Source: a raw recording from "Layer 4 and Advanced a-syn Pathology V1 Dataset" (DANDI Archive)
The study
Alpha-synuclein preformed fibrils (PFFs), which seed Lewy-like aggregates, were injected into mouse primary visual cortex (V1), and neuronal calcium was imaged there in vivo, in layer 4 (Scnn1a-Cre:GCaMP8s mice, 3-6 months after injection) and at an advanced stage (Thy1-jRGECO1a mice, 11-13 months).

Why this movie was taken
It is one of many runs collected to follow V1 activity after injection. It shows live mouse 1004 (Scnn1a-Cre:GCaMP8s) at 4 months, in a run labelled DG, read as drifting gratings; stimulus times are not stored. The file does not say whether this mouse got fibrils or was a control. Two-photon imaging; GCaMP8s, mainly in layer 4 excitatory neurons, brightens when they fire and does not label aggregates. Left: fluorescence. Right: same field, dF/F against each pixel's 30th percentile in the clip, 0% (black) to +83% (white); fine speckle is noise, embossed edges are tissue motion. The clip covers 59.6 s in 150 frames, each averaging 4 raw frames (10 Hz), from raw frames 775-1374 of 1500. Frames were rigidly aligned and smoothed; bleaching was not corrected. Spatial scale unknown. It was not chosen for its content and may be uneventful.

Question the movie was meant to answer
Which cells, if any, change in fluorescence during the run, when, and are changes isolated or shared across the field?

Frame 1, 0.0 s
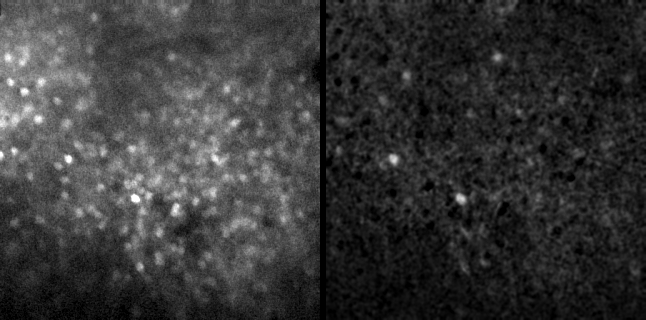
Layer 4 excitatory neurons of mouse primary visual cortex fill this field, and the clip opens with a shared rise apparently in progress while only a sparse few somata are strongly active. From other work, these cells receive visual input from the thalamus, amplify it through recurrent connections while local inhibitory neurons restrain them, and pass it mainly to layer 2/3. Spikes open voltage-gated calcium channels, and the calcium that enters binds GCaMP8s and brightens the soma; pumps and buffers then clear it, so the signal lags and outlasts the firing. Drifting gratings would normally recruit changing subsets of neurons as direction changes. The study asks whether seeded alpha-synuclein pathology alters this activity, but this mouse's treatment is unknown and aggregates are not labelled.

Two somata stand well above their own baselines, with a few others moderately raised. The tissue between somata is also about a tenth above its baseline across the whole field, and dark spots within it mark probable somata that rise less, so calcium is probably raised in many labelled dendrites and axons at once while most cell bodies stay near rest. The two leaders are also bright in raw fluorescence, but many equally conspicuous somata in the bright cluster at the field's edge show little dF/F, so their brightness probably reflects indicator expression or steady resting calcium. One frame cannot separate grating-evoked from spontaneous firing, or show whether these signals are rising or decaying.

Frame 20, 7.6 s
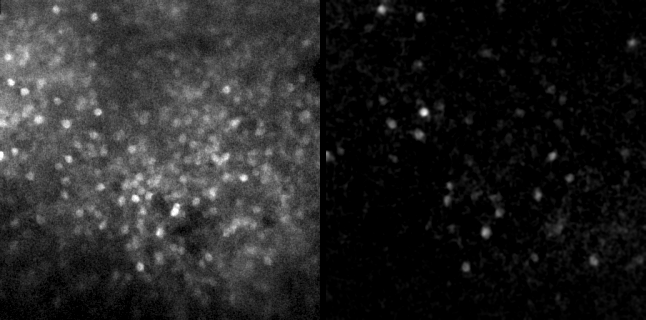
Layer 4 is driven together almost at once, then activity passes from one small set of neurons to another, as expected if changing excitatory drive recruits different cells while inhibition keeps firing sparse. Signal between somata doubles from 0.0 s to reach about 22% above baseline at 0.8 s, halves within the next 0.4 s and is gone by 3.2 s, so calcium probably rose and fell in many dendrites and axons together. The two somata active at the start climb to strong signal by 0.4 s, and a close neighbour of the central one bursts with the shared rise at 0.8 s. All three stay strong to about 1.6 s and then fade over several seconds, probably as firing dwindles.

Other cells follow on their own schedules. One soma brightens by 2.0 s and wanes after 2.8 s, another in the right half becomes the strongest at 2.8 s and fades slowly, and a third bursts at 5.2 s, dips, then brightens again by 6.8 s. By 7.6 s about a dozen scattered somata are modestly raised. This turnover could reflect grating direction or spontaneous activity.

A second, weaker shared rise comes at 5.2 s, reaching about 13%. Shared drive to the neuropil is the simplest reading, though a small focus shift remains possible.

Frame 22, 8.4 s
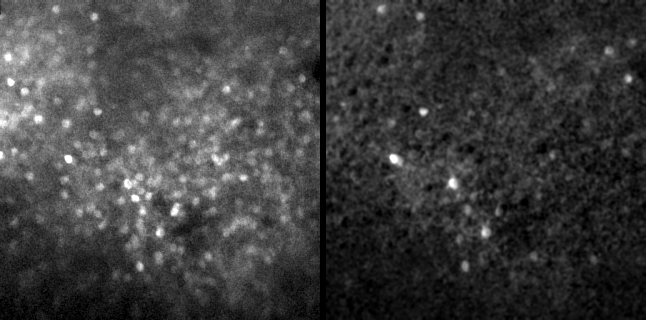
Layer 4 shifts from scattered single-cell activity to another shared rise with a few strong responders. Between 8.0 and 8.4 s two somata jump from weak or baseline signal to the brightest dF/F in the field. They are cells that already led during the shared rise near 1 s, one active from the start and the other the close neighbour that joined it at 0.8 s, so the same neurons can be re-engaged after a silent gap of several seconds. Two others near the opposite edge brighten more modestly. An onset within one 0.4 s step fits bursts of spikes driving calcium in faster than it can be cleared. Several cells raised at 7.6 s fade over the same interval, while one bright soma declines only slightly, so activity is still changing hands.

The tissue between somata brightens at 8.0 s and reaches about 15% above baseline at 8.4 s. Small dark spots remain within it, probably somata that have not joined the rise. This pattern favours calcium entering many labelled dendrites and axons together, perhaps under common visual or arousal-related drive. A focus shift remains possible, and without stimulus times a grating onset cannot be assigned.

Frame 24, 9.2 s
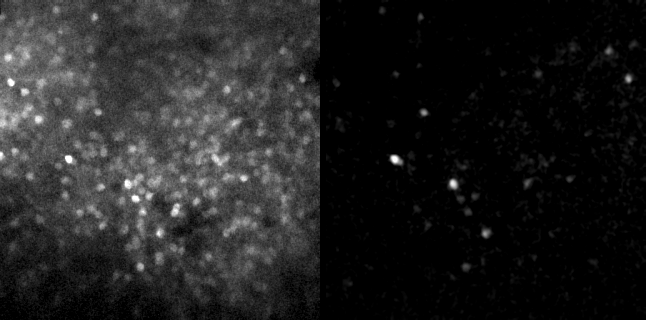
The shared rise in layer 4 ends within 0.8 s, while the strongest cells stay active. Signal between somata drops by 8.8 s and reaches or falls below baseline over most of the field by 9.2 s, with faint patches lingering mainly on the side away from the bright cluster. Common drive has probably ended, letting pumps and buffers clear calcium from dendrites and axons. The two leading somata keep their high dF/F and shape, which argues against a large focus shift, although a small one or a field-wide brightness change could still contribute to so broad a drop.

The central leader fades slightly by 9.2 s, while its partner stays near the top of the display range, so continued firing or slow clearance of a large calcium load could sustain them. Several weaker responders fade steadily. A few faint somata near the central leader stand out at 9.2 s, but the lost haze may simply have exposed them, so they are not clear new recruits.

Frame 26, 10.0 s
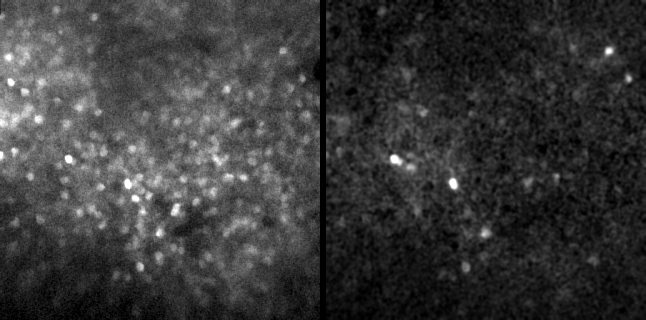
Layer 4 is driven together again: after a quiet step at 9.6 s, with only a faint return of haze, the tissue between somata brightens across nearly the whole field by 10.0 s. This comes less than 2 s after the previous shared rise, so common excitatory input probably waxes and wanes, through visual drive or arousal. A brief focus or brightness change could still add to it.

Individual responses are uneven, which a uniform brightness change would not produce. One soma far from the bright cluster jumps from weak to strong signal within 0.4 s, fitting a new burst, while its neighbour changes little. Another cell beside the brighter leader is recruited. Both leaders regain or exceed their earlier signal, so renewed calcium entry now seems likelier than slow clearance alone, although added haze inflates the gain. One moderate responder above them keeps fading, and the faint somata near the central leader sink into the haze, supporting the view that they were not new recruits.

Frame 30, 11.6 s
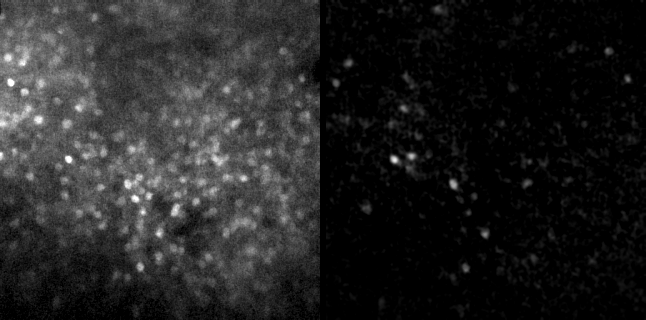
The second shared rise in layer 4 collapses, and activity passes to a few new cells as the leaders wind down. Signal between somata strengthens on the bright-cluster side at 10.4 s, fades first across the opposite half by 11.2 s, and is near or below baseline almost everywhere by 11.6 s. After the previous rise the last patches lay on the opposite side, so the shared drive probably weights different parts of the field each time, though slight focus tilt could also do this.

Both leaders stay near the top of the range through 10.8 s, as the shared signal holds, then drop by 11.6 s, the central one sooner, as expected when firing slows and calcium is cleared. The distant soma that burst at 10.0 s fades too, and so does the cell recruited beside the brighter leader.

Against this fall, another neighbour of that leader brightens from 10.4 s and holds its signal. Two somata in the bright cluster emerge by 11.2 s and persist as the haze vanishes, so their calcium rise is probably their own rather than neuropil contamination.

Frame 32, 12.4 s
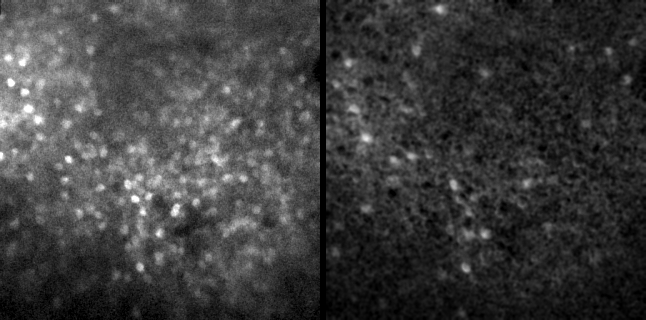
Layer 4 is driven together again, and this rise recruits a partly different set of cells. At 12.0 s the tissue between somata is still near baseline and the surviving responders are fading; by 12.4 s calcium signal rises across nearly the whole field, to about 15% above baseline and most strongly on the bright-cluster side. Dark spots again mark probable somata that have not joined, so much of the signal probably lies in dendrites and axons.

Two somata in the bright cluster go from little or no signal to clear responses within 0.4 s, and one also emerges as a bright cell in raw fluorescence, fitting a fresh burst. A few scattered cells brighten too. The strongest responder at 11.6 s gains nothing from the rise at 12.4 s despite the added haze, so the shared drive does not re-excite every recently active cell.

The last three rises began about 2 s apart, but the earlier ones, at 0.8, 5.2 and 8.4 s, were separated by 3 to 4 s, so the input waxes and wanes without a clear rhythm and cannot be tied to gratings. Inactive somata keep their contrast against the tissue as it brightens, which leaves little room for a focus shift.

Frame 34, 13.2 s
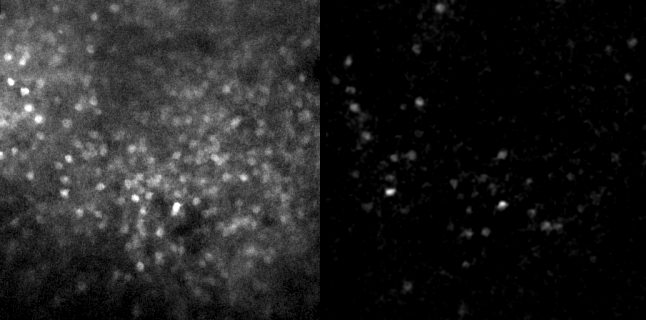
Layer 4's shared rise ends abruptly, but not before a new set of neurons has joined it. At 12.8 s calcium signal still fills the tissue between somata, and about two dozen scattered somata stand above their surroundings, many of them inconspicuous at 12.4 s. By 13.2 s the haze is at or below baseline almost everywhere.

Two of the recruits, well apart in the lower half of the field, are now the strongest responders. One bursts to high signal by 12.8 s and has begun to fall; the other climbs slightly as the haze disappears, so its calcium entry is probably its own firing outlasting the common drive. Both also brighten in raw fluorescence. A third recruit persists more weakly, while the two bright-cluster cells from 12.4 s fade.

So broad a fall within 0.4 s is still compatible with calcium clearance: in other work jGCaMP8s loses half its signal in about 0.2 s in fly neurons, and calcium changes are especially rapid in thin axons and dendrites (PMC10060165). Embossed edges at 12.8 s indicate slight tissue motion, but somata that never respond dim only by about as much as the tissue over and around them and keep their contrast, so neuropil calcium explains most of the fall.

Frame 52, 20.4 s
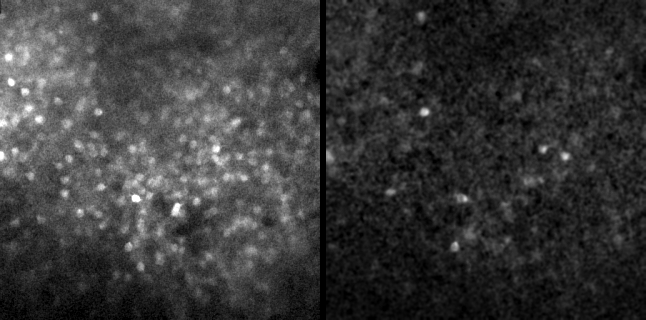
Layer 4 is driven together three more times and keeps turning over its active set, while the strongest cells run on their own schedules. Signal between somata rises to about 10% above baseline at 14.4 s and at 17.6-18.0 s, then jumps from 8% below to 13% above between 20.0 and 20.4 s. These gaps of about 3 and 2.5 s do not continue the closer spacing seen before, so a fixed rhythm is unlikely.

One leader from 13.2 s stays strong at 14.4 s and fades over the next seconds, while the other has dimmed by 14.4 s and peaks again at 15.6 s although the haze is gone, so it probably fired a second burst. A soma at the field's edge, above the bright cluster, bursts with the 14.4 s rise and remains visible at 16.8 s, when almost the whole field is at or below baseline.

The 18.0 s rise brings a largely new set of cells; the haze retreats to the bright cluster at 19.2 s and returns everywhere by 20.4 s. One soma in the upper field responds through all three moments and is brightest at 20.4 s, also in raw fluorescence, beside a neighbour active earlier that is now quiet. Another recruit rises and falls with the haze but well beyond it, as expected if shared drive makes that cell fire.

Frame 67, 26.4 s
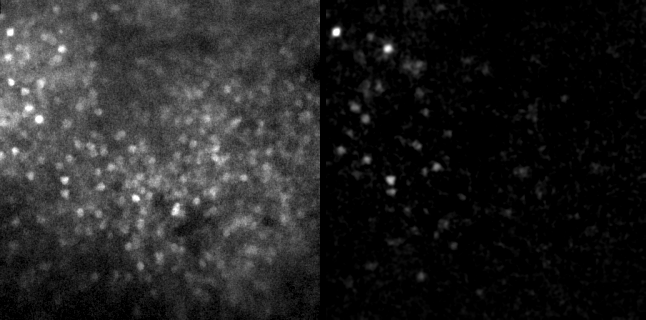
Layer 4 stays under shared drive for about four seconds, the longest spell so far, while activity moves from widely scattered neurons to a new group concentrated on the bright-cluster side. Signal between somata climbs to about 19% above baseline at 22.4 s, dips at 23.2 s, and holds near 14% until 25.2 s, by then two to three times stronger around the cluster than across the opposite half.

The upper soma from 20.4 s stays strong from 20.8 to 22.0 s alongside several distant cells. A central soma, one of the two active when the clip opened, jumps from moderate signal at 21.6 s to the strongest response at 22.0-22.4 s, fitting a fresh burst, and these cells then fade over the next two seconds. By 24.4 s about ten mostly new cells respond on the cluster side.

By 25.6 s the haze has collapsed, yet two cluster somata, one of them newly recruited, become the strongest and hold through 26.4 s while most companions weaken, so continued firing probably sustains them. Two touching neurons show separate timing: one is bright at 21.6 s, while its neighbour responds only from 24.4 s. A change in grating could favour this regional group, but spontaneous drive could too.

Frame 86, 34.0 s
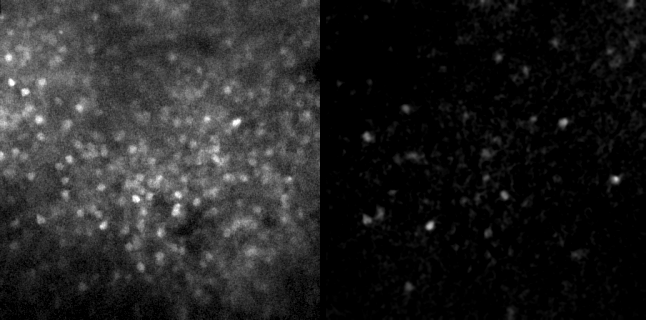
Layer 4 activity leaves the bright-cluster group and passes through scattered neurons, some of which respond repeatedly, with brief shared rises at each end of this stretch. Signal between somata jumps to about 12% above baseline at 26.8 s and is nearly gone 0.4 s later. The two cluster leaders dim through 27.6 s and have faded by 30.4 s. A soma below the cluster bursts to become the strongest responder at 28.8 s, decays over the next few seconds and brightens again, more weakly, from 33.6 s. Another, on the opposite side, is active at 28.8-30.4 s, nearly silent at 32.8 s and back by 33.6 s. Recurring drive, such as a preferred grating returning, could re-engage such cells, but so could spontaneous firing.

The signal between somata is weak through the middle of the interval, returning modestly at 31.6-32.0 s as two upper somata burst, then dropping below baseline by 32.8 s. A lower soma instead climbs to its peak through that drop, so its rise is probably its own firing. A second clear shared rise, about 10%, fills the field at 33.2-33.6 s. Within it a soma near the far edge goes from baseline to strong signal and stays raised at 34.0 s, when the haze has collapsed again.

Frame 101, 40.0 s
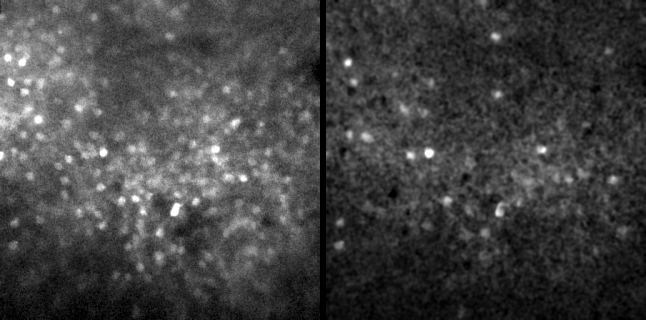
Layer 4 falls into a field-wide lull, then climbs back into shared activity through a succession of different neurons. By 35.2-36.0 s nearly all tissue is at or below baseline, with only a few weak somata left; 35.6 s is the lowest point so far. A soma in the right half bursts first, at 36.4 s, while the surrounding tissue is still below baseline. At 36.8 s calcium signal returns across the field, and a soma below the bright cluster, almost invisible at 36.0 s, is already the strongest responder, fitting a fresh burst.

Leadership then passes on. An upper soma and the far-edge cell from 34.0 s are strong at 38.0 s, two cluster somata lead at 39.2 s, and by 40.0 s another neuron becomes the brightest in the field beside a weaker co-recruited neighbour. The soma that burst at 28.8 s brightens again at 38.0 s, supporting recurrent engagement, though its cause remains unknown.

Signal between somata drops back almost to baseline at 37.2 s, then stays raised from 37.6 s and doubles at 40.0 s to about 19%, so common drive is more sustained here than in the brief rises before. Focus could add to the haze but hardly explains these staggered onsets.

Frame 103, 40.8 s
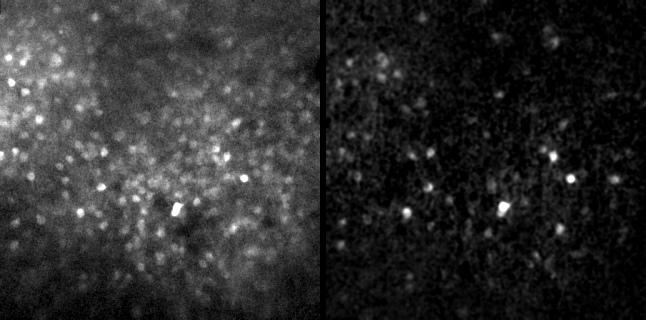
Layer 4 ends this shared rise with a handover: within 0.4 s a new set of widely spaced neurons bursts, and it outlasts the common signal. At 40.4 s the lower central cells and somata to their right go from weak or near baseline to the strongest responses, also clear in raw fluorescence. Nearby, one neuron fades as its close neighbour takes over. About two dozen somata stand above their surroundings at 40.4-40.8 s, a recruitment about as broad as at 12.8 s. Signal between somata holds near its peak, about 18% above baseline, at 40.4 s and falls to about a third of that by 40.8 s, yet these cells stay bright and one soma in the lower field climbs through the fall, so its calcium rise is probably its own firing. The 40.0 s leader decays.

One recruit at 40.4 s shows a thin process running toward the leader's weaker companion, gone by 40.8 s while its soma remains raised. This is probably a dendrite filled with calcium during a burst; thin processes clear calcium faster than somata, though a small focus shift could also hide it. Its course does not establish a connection.

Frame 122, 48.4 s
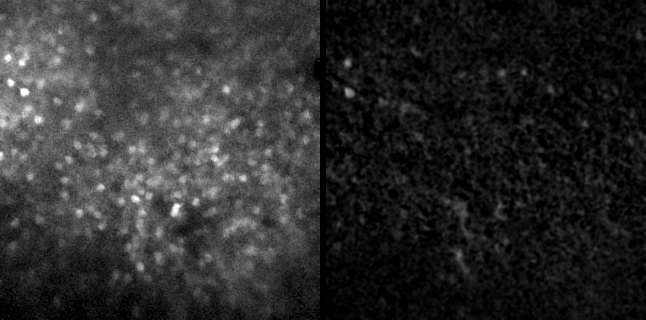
Layer 4 winds down from the widespread burst and hands activity back to a few cells in the bright cluster, with weaker shared rises on the way. Most 40.8 s responders fade over about 2.5 s, as expected once firing slows and pumps clear calcium; the lower central cells fade last and partly rebrighten as signal between somata rises to about 12% above baseline at 44.0-44.4 s, probably through renewed firing. An earlier rise, about 9%, at 42.4 s coincides with a burst in one cluster soma, which fades by 43.6 s; a different one beside it goes from weak to the brightest in the field at 44.0 s. Two widely separated cells outside the cluster follow by 44.8 s.

Those two weaken by 47.2 s, while the cluster soma stays bright and two others in or near the cluster join it, even as signal between somata falls below baseline. Their calcium rise is therefore probably their own.

By 48.4 s only two cluster somata remain clear, weaker than before, as diffuse signal starts to return. Thin, curved signals in the lower central field may be calcium-filled processes, but the nearby bright cell now shows a crescent-shaped edge, so slight tissue motion could produce these.

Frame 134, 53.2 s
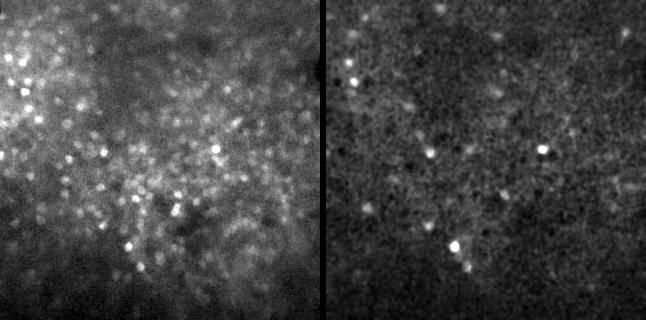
Layer 4 is driven together briefly at 48.8 s, drops almost silent by 50.0 s, then rebuilds through a series of rises that end in one of the largest of the clip so far. A cell in the lower field bursts to the strongest dF/F at 50.8 s, as weak shared signal returns mainly around the bright cluster, and decays gradually. In the cluster, the upper of the two somata from 48.4 s rebrightens by 51.6 s, while the other gives way to a neighbour that was inconspicuous at 50.8 s.

A cell in the right half starts to brighten at 51.6 s, with the tissue between somata still near baseline, and reaches the strongest signal at 52.0 s together with a shared rise of about 11%. It stays bright at 52.4 s when that rise has gone, so its firing accompanies and outlasts one shared event rather than simply anticipating the next. The next comes at 53.2 s: signal climbs to about 20% across the field, and a lower soma jumps from weak to leading beside a raised companion. Left of centre, one neuron fades as its close neighbour strengthens, which common drive or focus alone hardly explains.

The thin signals at 48.4 s lay near this lower pair, so some were probably soma edges shifted by motion rather than processes.

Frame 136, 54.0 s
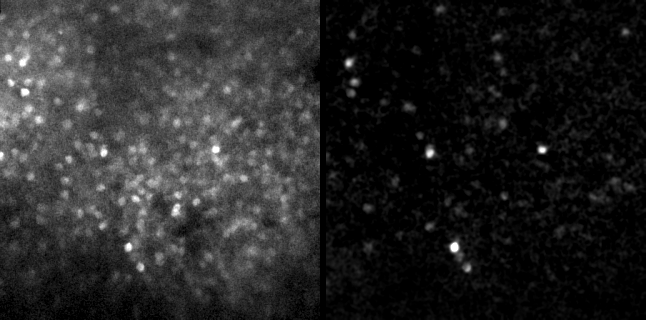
Layer 4's shared rise ends within 0.8 s, leaving the neurons that were bursting most strongly to stand alone. Signal between somata thins by 53.6 s and falls to baseline almost everywhere by 54.0 s, and the weaker responders scattered below the centre sink with it. The lower leader holds near the top of the range and its companion stays raised, while the right-hand soma, active before the rise, dims only a little. A soma left of centre instead strengthens by 53.6 s as the haze is already falling, so it probably fired further spikes of its own.

In the bright cluster the upper soma persists, its partner fades, and a touching neighbour just below becomes distinct, a small handover.

Several conspicuous cluster somata without clear dF/F responses also dim in raw fluorescence by 54.0 s. The tissue around them dims by about three quarters as much, so most of their loss is light from calcium falling in overlying dendrites and axons; a slight focus shift may add the rest, but it would not darken the tissue between somata.

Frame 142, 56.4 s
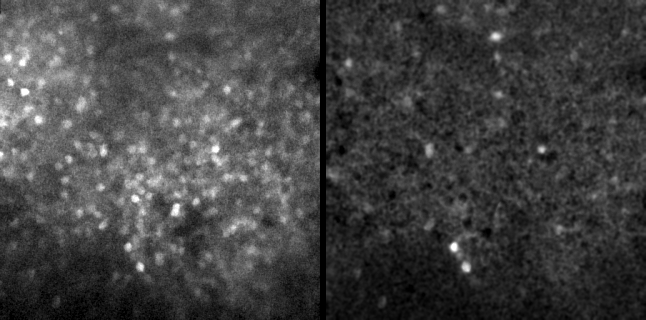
Layer 4 spends about two seconds clearing the last burst, then is driven together again, with at least one neuron rising ahead of the crowd. The upper bright-cluster soma, the soma left of centre and the right-hand soma fade gradually from 54.4 s, as expected when firing drops and pumps remove calcium. The lower leader stays near the top of the range through 55.2 s and only then dims, so its firing probably continued longer.

An upper soma begins to brighten at 55.6 s and keeps climbing, and another below it emerges by 56.0 s, while signal between somata is still weak and mainly away from the bright cluster. By 56.4 s that signal fills nearly the whole field, leaving dark spots where probable somata did not join. The lower leader's companion jumps from weak to matching it, also in raw fluorescence, fitting a fresh burst, whereas the fading cluster and central cells gain little. A focus shift could add to the haze but hardly explains such selective recruitment.

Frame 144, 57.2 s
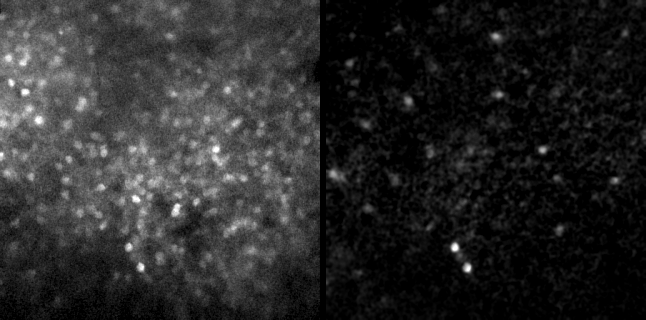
Layer 4's shared rise lasts less than a second, but it leaves a wider scatter of individually active neurons than it began with. Signal between somata still fills the field at 56.8 s, when a soma just beside the bright cluster jumps from weak to strong and another at the field's edge below the cluster emerges, each fitting a fresh burst. Two somata in the right half also brighten. By 57.2 s the haze has collapsed to near baseline, apart from a faint patch near the centre, yet all four remain visible, so their calcium is probably their own rather than neuropil contamination.

The lower pair stays near the top of the range throughout, probably through continued firing, whereas the upper soma that led the rise dims and the soma left of centre nearly fades out. Conspicuous cluster somata without clear responses again dim in raw fluorescence, but no more than the tissue around them. A change in overall brightness would have dimmed these brighter cells more, and a loss of focus would have cost them contrast, so the abrupt fall is mostly calcium leaving dendrites and axons.

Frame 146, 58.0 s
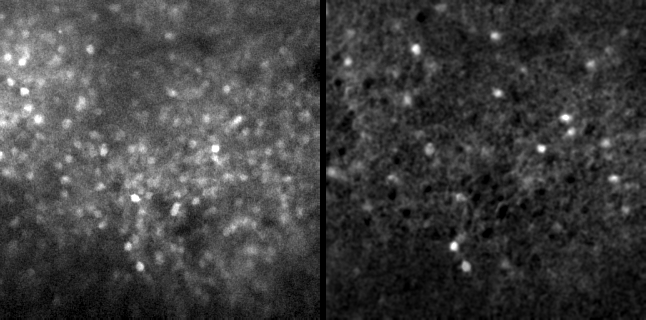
Layer 4 is driven together again, less than 2 s after the previous shared rise began, and the rise draws in fresh neurons. At 57.6 s calcium signal between somata sinks further on the bright-cluster side, and only surviving responders stand out; by 58.0 s it fills nearly the whole field at about 17% above baseline, with small dark spots probably marking somata that have not joined.

Within that 0.4 s, a soma just beyond the bright cluster and two close neighbours in the right half go from near baseline to strong responses, fitting new bursts. The right-hand soma below them regains strength, probably through renewed firing. The lower pair stays active, though one member weakens despite the haze, and the soma beside the cluster that burst at 56.8 s stays below its peak, so shared drive again re-excites cells selectively.

Inactive cluster somata brighten about as much as the tissue around them and their contrast hardly changes, so a return of focus is not needed. The broad rise is probably calcium entering many dendrites and axons together, and the strong individual onsets stand clearly above it.

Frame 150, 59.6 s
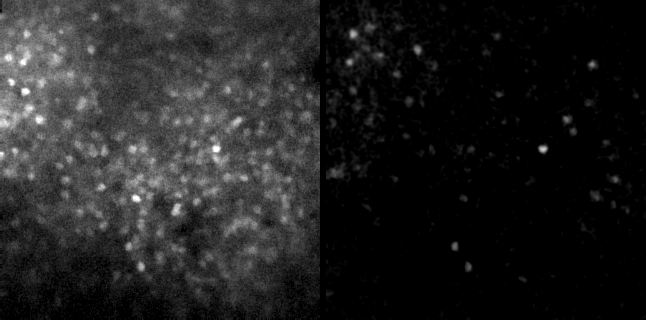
Layer 4's last shared rise recruits the bright cluster at its height, then winds down over about a second. By 58.4 s, with signal between somata about 19% above baseline, one cluster soma goes from near baseline to strong and the one below it from moderate to strong, fitting fresh bursts. The weaker member of the lower pair regains signal, and of the two close neighbours in the right half, one fades as the other strengthens.

Signal between somata then thins in steps, to 14%, 7% and finally below baseline at 59.6 s, lingering longest around the cluster. So gradual a fall fits waning drive and calcium clearance. At 59.6 s inactive somata outside the cluster also lose about a tenth of their contrast, so a slight focus shift may add to the dimming of cells there, without explaining the loss of signal between them. The right-hand soma is strong throughout and stands out most at the end, probably through continued firing.

Across the minute, then, layer 4 combines staggered single-cell bursts with some twenty shared rises, and most abrupt single-cell onsets fall within or just after one of them. The shared part is probably mainly neuropil calcium. Without stimulus times or treatment, neither can be tied to gratings or pathology.

